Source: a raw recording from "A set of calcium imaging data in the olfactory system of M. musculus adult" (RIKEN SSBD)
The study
In vivo two-photon GCaMP imaging of sensory neurons, their axon terminals in olfactory bulb glomeruli, and mitral/tufted cells, comparing activity during nasal airflow and during odors. This is one trial of a series on mechanosensory (airflow) responses; it was not chosen for what it shows and may be uneventful.

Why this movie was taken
To record olfactory sensory neuron cell bodies in the olfactory epithelium of a living mouse under artificial sniffing (one cycle per 0.6 s, inferred), then probably an unnamed odor. Site and odor are inferred from a folder name. Stimulus times are not recorded; odor onset is put at about 49 s, an estimate from sampled trials of the series. Both panels show the same 509 x 24 µm strip, 0.66 µm per pixel. Top: GCaMP fluorescence (variant not recorded; brighter when calcium rises). Bottom: dF/F against the 42-47 s mean: black no change, red +18%, yellow +48%, white +90% or more, blue -15%, cyan -30%. 282 frames, 0.106 s apart, each the mean of 3 scans, from 30.0 to 59.8 s of a 60 s recording. Both panels are smoothed; detector offset is not subtracted. No motion or bleaching correction; airflow may move the tissue.

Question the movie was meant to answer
Does fluorescence in the sensory neuron cell bodies change during artificial sniffing or the probable odor period, and if so where and when?

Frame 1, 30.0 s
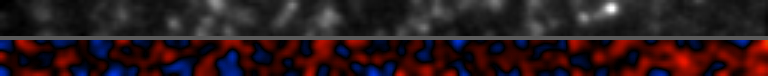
The olfactory epithelium is a packed sheet of sensory neurons, each a small bipolar cell with a dendrite ending in cilia in the nasal mucus and an axon running to one glomerulus in the olfactory bulb. Odorant binding activates Golf and adenylyl cyclase 3; cAMP opens cyclic nucleotide-gated channels, calcium enters, and chloride efflux adds to the depolarization. Spikes then open voltage-gated calcium channels in the soma, so somatic GCaMP mostly reports firing. In other work, many of these neurons also responded to pressure through the same cAMP pathway, so airflow alone may excite them. This trial asks whether artificial sniffing, then a probable odor, changes somatic calcium.

At 30 s the neurons appear near rest. A few spots of roughly soma size stand out from dim, crowded tissue, and the brightest one has a fainter neighbour. That cell may hold more resting calcium, express more GCaMP or simply lie in better focus; brightness alone cannot tell. Departures from the later baseline are small and mixed in sign, and do not outline individual cells, as expected from photon noise in dim tissue. A slightly raised stretch beyond the brightest cell could be weak shared activity, slow drift or tissue movement. One frame cannot show sniff-locked activity.

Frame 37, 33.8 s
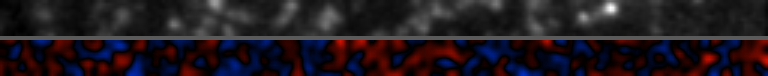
The sensory neurons stay near their resting calcium level over these four seconds, with no sustained rise or fall in any cell body. The brightest cell, its fainter neighbour and the dimmer somata show no lasting change in brightness or place. A burst of spikes should load a soma with calcium that GCaMP reports for several hundred milliseconds or longer; no cell outline fills and stays filled.

The epithelium does keep time with the airflow. Averaged over the strip, fluorescence rises and falls by about 2% either side of its mean every 0.6 s through the six cycles so far, so artificial sniffing is evidently under way. The stretch beyond the brightest cell swings slightly more, about 3%, and its raised look at 30.0 s was a peak of this cycle rather than drift or bleaching.

Because dim, cell-poor tissue pulses too, airflow moving the tissue is the likelier cause. Weak calcium entry shared by many neurons, driven by pressure through the cAMP pathway, could look the same.

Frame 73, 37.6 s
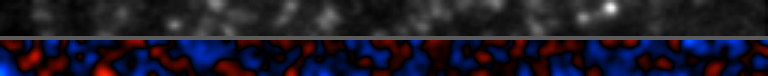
The sensory neurons remain near resting calcium, and none shows a sustained response. The brightest cell, its fainter neighbour and the dimmer somata keep their brightness and place. Brief local rises and falls in dim tissue reverse within about 0.6 s and do not fill a cell outline; they are photon noise riding on the sniff rhythm rather than spike bursts. Sparse spontaneous firing, known in these neurons from other work, could continue below this detection limit.

The rhythm keeps its size and timing, about 2% either side of the mean per 0.6 s cycle. The stretch beyond the brightest cell now looks low because 37.6 s falls near a trough, not because calcium there has declined; averaged over whole cycles it stays within about 1% of its later baseline.

Sniffing therefore loads no visible soma with lasting calcium. The neurons in view may lack mechanical sensitivity, receive too weak a stimulus, or have adapted, probably through calcium-calmodulin feedback on the cyclic nucleotide-gated channels. The absence of visible responses cannot separate these.

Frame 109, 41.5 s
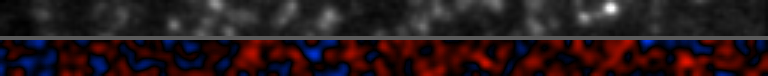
The epithelium goes on pulsing with each artificial sniff, while identifiable neurons stay at rest. The strip is low at 38.3 s and raised at 39.0, 40.2 and 41.5 s, but these moments are troughs and peaks of the same 0.6 s cycle. Averaged over whole cycles, the tissue stays within about half a percent of its later baseline, so there is no slow rise in calcium.

The brightest neuron takes part, swinging by about 4-5% either side of its mean in step with its surroundings. Its sideways shift is only about 0.1 µm per cycle, and the light summed over the whole cell swings equally, so sideways movement alone is not enough. Airflow could press the epithelium slightly through the focal plane or alter its optics; pressure-driven calcium entry could also contribute.

Nearly all the tissue pulses at one phase, with or without distinct somata. Neurons with different mechanical sensitivities would probably rise at different sizes and delays, so a whole-tissue movement remains the likelier cause.

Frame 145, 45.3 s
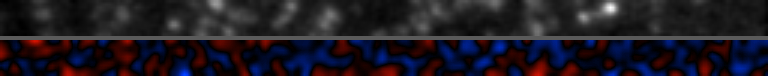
The sensory neurons remain near resting calcium, and the epithelium keeps its 0.6 s pulse at the same size, about 2% either side of the mean. The strip is raised at 42.1 s and slightly low by 44.6 to 45.3 s because those moments sample different parts of the sniff; averaged over whole cycles its level moves by less than about 1%. The brightest neuron, its fainter neighbour and the dimmer somata keep their average brightness and place, so no identifiable cell shows a burst of firing.

So regular a pulse, neither growing nor fading over some 25 sniffs, shows no visible adaptation. Sensory neurons driven strongly through the cAMP cascade would probably adapt, as calmodulin feedback reduces channel opening, so this steadiness suits airflow moving the tissue better than strong mechanical excitation. A weak, non-adapting calcium response remains possible.

This near-quiet state, with sniffing already running, is the reference for the probable odor.

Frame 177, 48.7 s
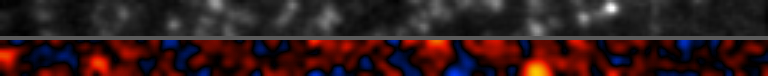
One sensory neuron now shows the first calcium rise that clearly fits an identifiable soma. This cell, at the edge of the strip about 50 µm from the brightest neuron, stays within noise through 48.1 s, reaches nearly 20% above baseline by 48.4 s and about 40% by 48.7 s. A climb this fast is what spikes opening somatic calcium channels should produce. The brightest neuron and its fainter neighbour barely change, which argues against a general focus shift, although the cell is cut by the edge and local movement could add to its signal.

Smaller rises, about 15-25%, appear at several other spots, including one about 70 µm away that begins almost as early. The tissue around them was low at 47.8 s and raised at 48.1 and 48.7 s, which is the continuing sniff cycle, so the smallest of these need confirmation.

The timing is close to the estimated odor onset, so the cell's receptor may be binding odorant and driving the cAMP cascade. Sniffing has run throughout without such a response, so airflow alone is a poor explanation. Spontaneous firing remains possible; persistence and recruitment of other somata would favour odor.

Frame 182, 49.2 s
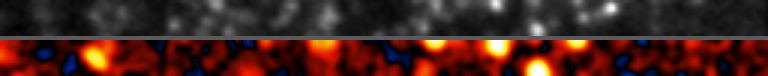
Several sensory neurons are now loading calcium together, the recruitment that favours a stimulus-driven response, probably to odor, over one cell's spontaneous burst. The first responder climbs steadily to about 90% above baseline. A second soma about 32 µm away, only about 15% raised at 48.7 s, catches up by 49.2 s. Two spots that were tentative before, one about 70 µm and one about 290 µm from the first responder, grow to roughly 65-70%, as does a soma about 33 µm away on the brightest neuron's side; another about 140 µm away reaches about 40%. The responders lie on opposite edges and inside the strip, so a simple sideways shift cannot explain them.

The brightest neuron, its fainter neighbour and many other somata stay near baseline. That mosaic fits neurons that, in other work, each express one receptor type [PMC4111858]: only those binding the odorant would fire. Differing onsets may reflect receptor affinity or odorant arrival. The rises build for about 0.8 s, just over one sniff, which suggests continuing spikes plus GCaMP lag. They are many times larger than the sniff-locked pulse that preceded them, so a change in the stimulus is likelier than airflow alone.

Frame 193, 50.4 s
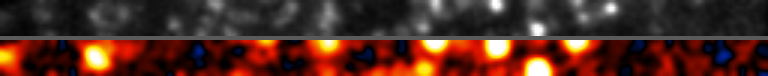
The responding sensory neurons hold their calcium high for more than a second, about two sniffs, so this is sustained activity rather than a single burst. The first two responders stay at or above 90%, where the display ceiling hides any further rise. The soma 70 µm from the first responder and the one about 33 µm away, toward the brightest neuron, climb to near that level by 50.4 s. The cell 290 µm away strengthens too, and weaker somata, including one at the strip's far end, join less steadily.

The brightest neuron and its neighbour still do not join, so selectivity persists. Continued odorant binding probably keeps cAMP channels open and the cells spiking, with slow GCaMP decay bridging gaps between sniffs. Sniffing before the response did not drive these cells.

The surrounding tissue also brightens: averaged over whole sniffs it rises to about 5% above baseline by 50 s, mainly along the stretch containing responders and only about 1% beyond the brightest neuron. Processes and out-of-focus cells responding to the same stimulus, or light spreading from the responders, could supply this. The dips near 49.6 and 50.1 s are troughs of the ongoing 0.6 s sniff pulse.

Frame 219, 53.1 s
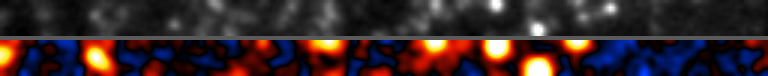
The odor-responsive ensemble, if odor is the stimulus, reaches its peak between about 51 and 52.5 s and begins to sag unevenly by 53.1 s, with little new recruitment. The first two responders remain at the display ceiling, which hides most of their change, and the soma 70 µm from the first stays close to it. The far-end soma becomes a steadier member. The soma about 33 µm from the first responder, toward the brightest neuron, has already lost more than a quarter of its peak increase, and the cell 290 µm away about a seventh. The brightest neuron still does not join. Continued cAMP signaling and spiking probably still offset much of the calcium extrusion, but adaptation or falling odorant may already be reducing the drive.

Weakly driven cells fade sooner. A dim soma beside the responder 70 µm away and another about 180 µm from the first responder fall from about 35% to 25% between 51.7 and 53.1 s once the sniff pulse is averaged out.

The surrounding tissue is raised at 50.4, 51.7 and 52.2 s but lower at 50.8, 52.7 and 53.1 s, the same 0.6 s pulse seen before the response. Because dim, cell-poor tissue takes part and its size has not grown, airflow-driven movement remains its likelier source.

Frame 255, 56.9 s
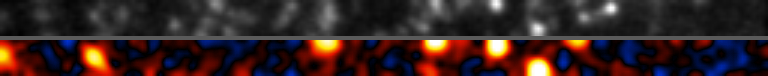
The responding sensory neurons lose calcium at clearly different rates while the ensemble stays active. The cell about 33 µm from the first responder, toward the brightest neuron, falls fastest, from near the display ceiling at 53.1 s to roughly half that by 56.3 s. The cell 290 µm away declines more slowly, from about 90% to 60-65%. Their sizes at single moments also swing with each sniff, so an apparent rebound at 56.9 s in the faster cell is not a recovery. The first two responders remain near the ceiling, but their somata dim and their saturated cores shrink, revealing a decline the ceiling partly hid. A weak responder about 180 µm from the first is almost back to baseline.

The soma 70 µm away and one about 140 µm away hold up better. With the brightest neuron steady, bleaching or a general focus shift cannot easily explain this mixture. Decay over several seconds is probably slower than GCaMP unloading after firing stops, so the cells probably keep spiking less. Calmodulin feedback on the cyclic nucleotide-gated channels [PMC7198493] could produce this, as could falling odorant concentration; unequal receptor affinity would then spread the rates.

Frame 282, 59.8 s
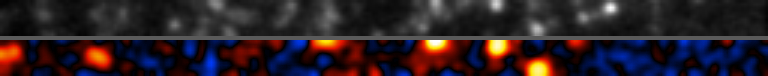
Most responding sensory neurons keep losing calcium but do not return to rest before the recording ends. The first two responders now fall below the display ceiling, to roughly 65-75%. The cell about 33 µm from the first, toward the brightest neuron, drops to about 20-30%, and the far-end soma and the cell 290 µm away to about 30-45%. The cell about 140 µm away, which I had grouped with the more stable ones, also weakens to about 45%. Only the soma 70 µm away keeps a core near the ceiling, while the brightest neuron stays steady. One weak responder, about 180 µm from the first, has returned to baseline.

The surrounding tissue is raised at 58.8 s and low at 57.4, 59.3 and 59.8 s, the same 0.6 s sniff pulse present since the start. The phases at 57.4 and 59.8 s are similar, and the decline persists when whole cycles are averaged, so sniffing alone does not explain it.

Adaptation or falling odorant probably reduces firing while calcium is extruded. The lasting change is therefore a selective response from about 48.4 s, probably to odor; sniffing adds a regular pulse of about 2% that is probably mechanical.

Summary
Olfactory sensory neurons turn odorant binding into cAMP, open cation channels and fire; spikes then admit calcium to the soma, where GCaMP reports it. From 30 to about 48 s, identifiable somata stayed near resting calcium while the whole tissue pulsed by about 2% every 0.6 s, the sniff period. One soma began to rise at 48.4 s and reached about 40% at 48.7 s. A second about 32 µm away caught up by 49.2 s, and about seven somata, plus a few weaker ones, eventually joined, scattered along some 380 µm. The tissue among them rose by about 5%. Most responders peaked between 51 and 52.5 s, while the brightest resting neuron and many others stayed near baseline. This mosaic fits neurons that each express one receptor type. Calcium then fell at unequal rates, in some cells by 53.1 s, but most responders remained raised at 59.8 s. Continued but weakening transduction, through adaptation or falling odorant, probably explains this time course.

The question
Yes, in two ways. During sniffing alone, fluorescence pulses at 0.6 s from the first second, by about 2% either side of the mean across the tissue and 4-5% in the brightest neuron, but no soma shows a lasting rise. The pulse keeps the same timing in three further trials of this field. Nearly all tissue, even cell-poor parts, shares one phase, so airflow moving the tissue is likelier than neural calcium, which is not excluded. During the probable odor period, selected somata rise from 48.4 s, spread by 49.2-50.4 s, peak at about 51-52.5 s and partly decline by 59.8 s. The same cells respond at nearly the same time in those other trials, so a timed stimulus, not chance firing, drives them. That it is odor remains inferred, without a stimulus record or odor-free trial. Cut-off cells, the display ceiling and unsubtracted offset make amplitudes approximate.

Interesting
1. Responders lose calcium at different rates: the soma 70 µm from the first responder keeps a core near the ceiling at 59.8 s, while the one about 33 µm away, toward the brightest neuron, falls to about 20-30%. The same contrast recurs in the three other trials, so it belongs to the cells. Receptor affinity or adaptation may differ; the cause is unknown. Vary concentration and pulse length, with unclipped traces.

2. The tissue pulse rises faster than it falls and does not fade over nearly 50 sniffs. Rhythmic air movement is thought to excite these neurons partly through mechanosensation [PMC7378796], and breath-locked somatic responses have been imaged in other mice [PMC9354957], so some of it could be calcium. I favour movement, with moderate confidence. A calcium-insensitive reference fluorophore, or neurons lacking the cyclic nucleotide-gated channel, would decide.

3. The second responder, dim at rest, came to rival the brightest neuron, which never responded. Resting brightness therefore did not predict recruitment here. The bright cell may have an untuned receptor, more GCaMP or high resting calcium; I am confident only of the contrast. Test an odor panel, then a general activator such as forskolin, alongside ratiometric calcium measurement.

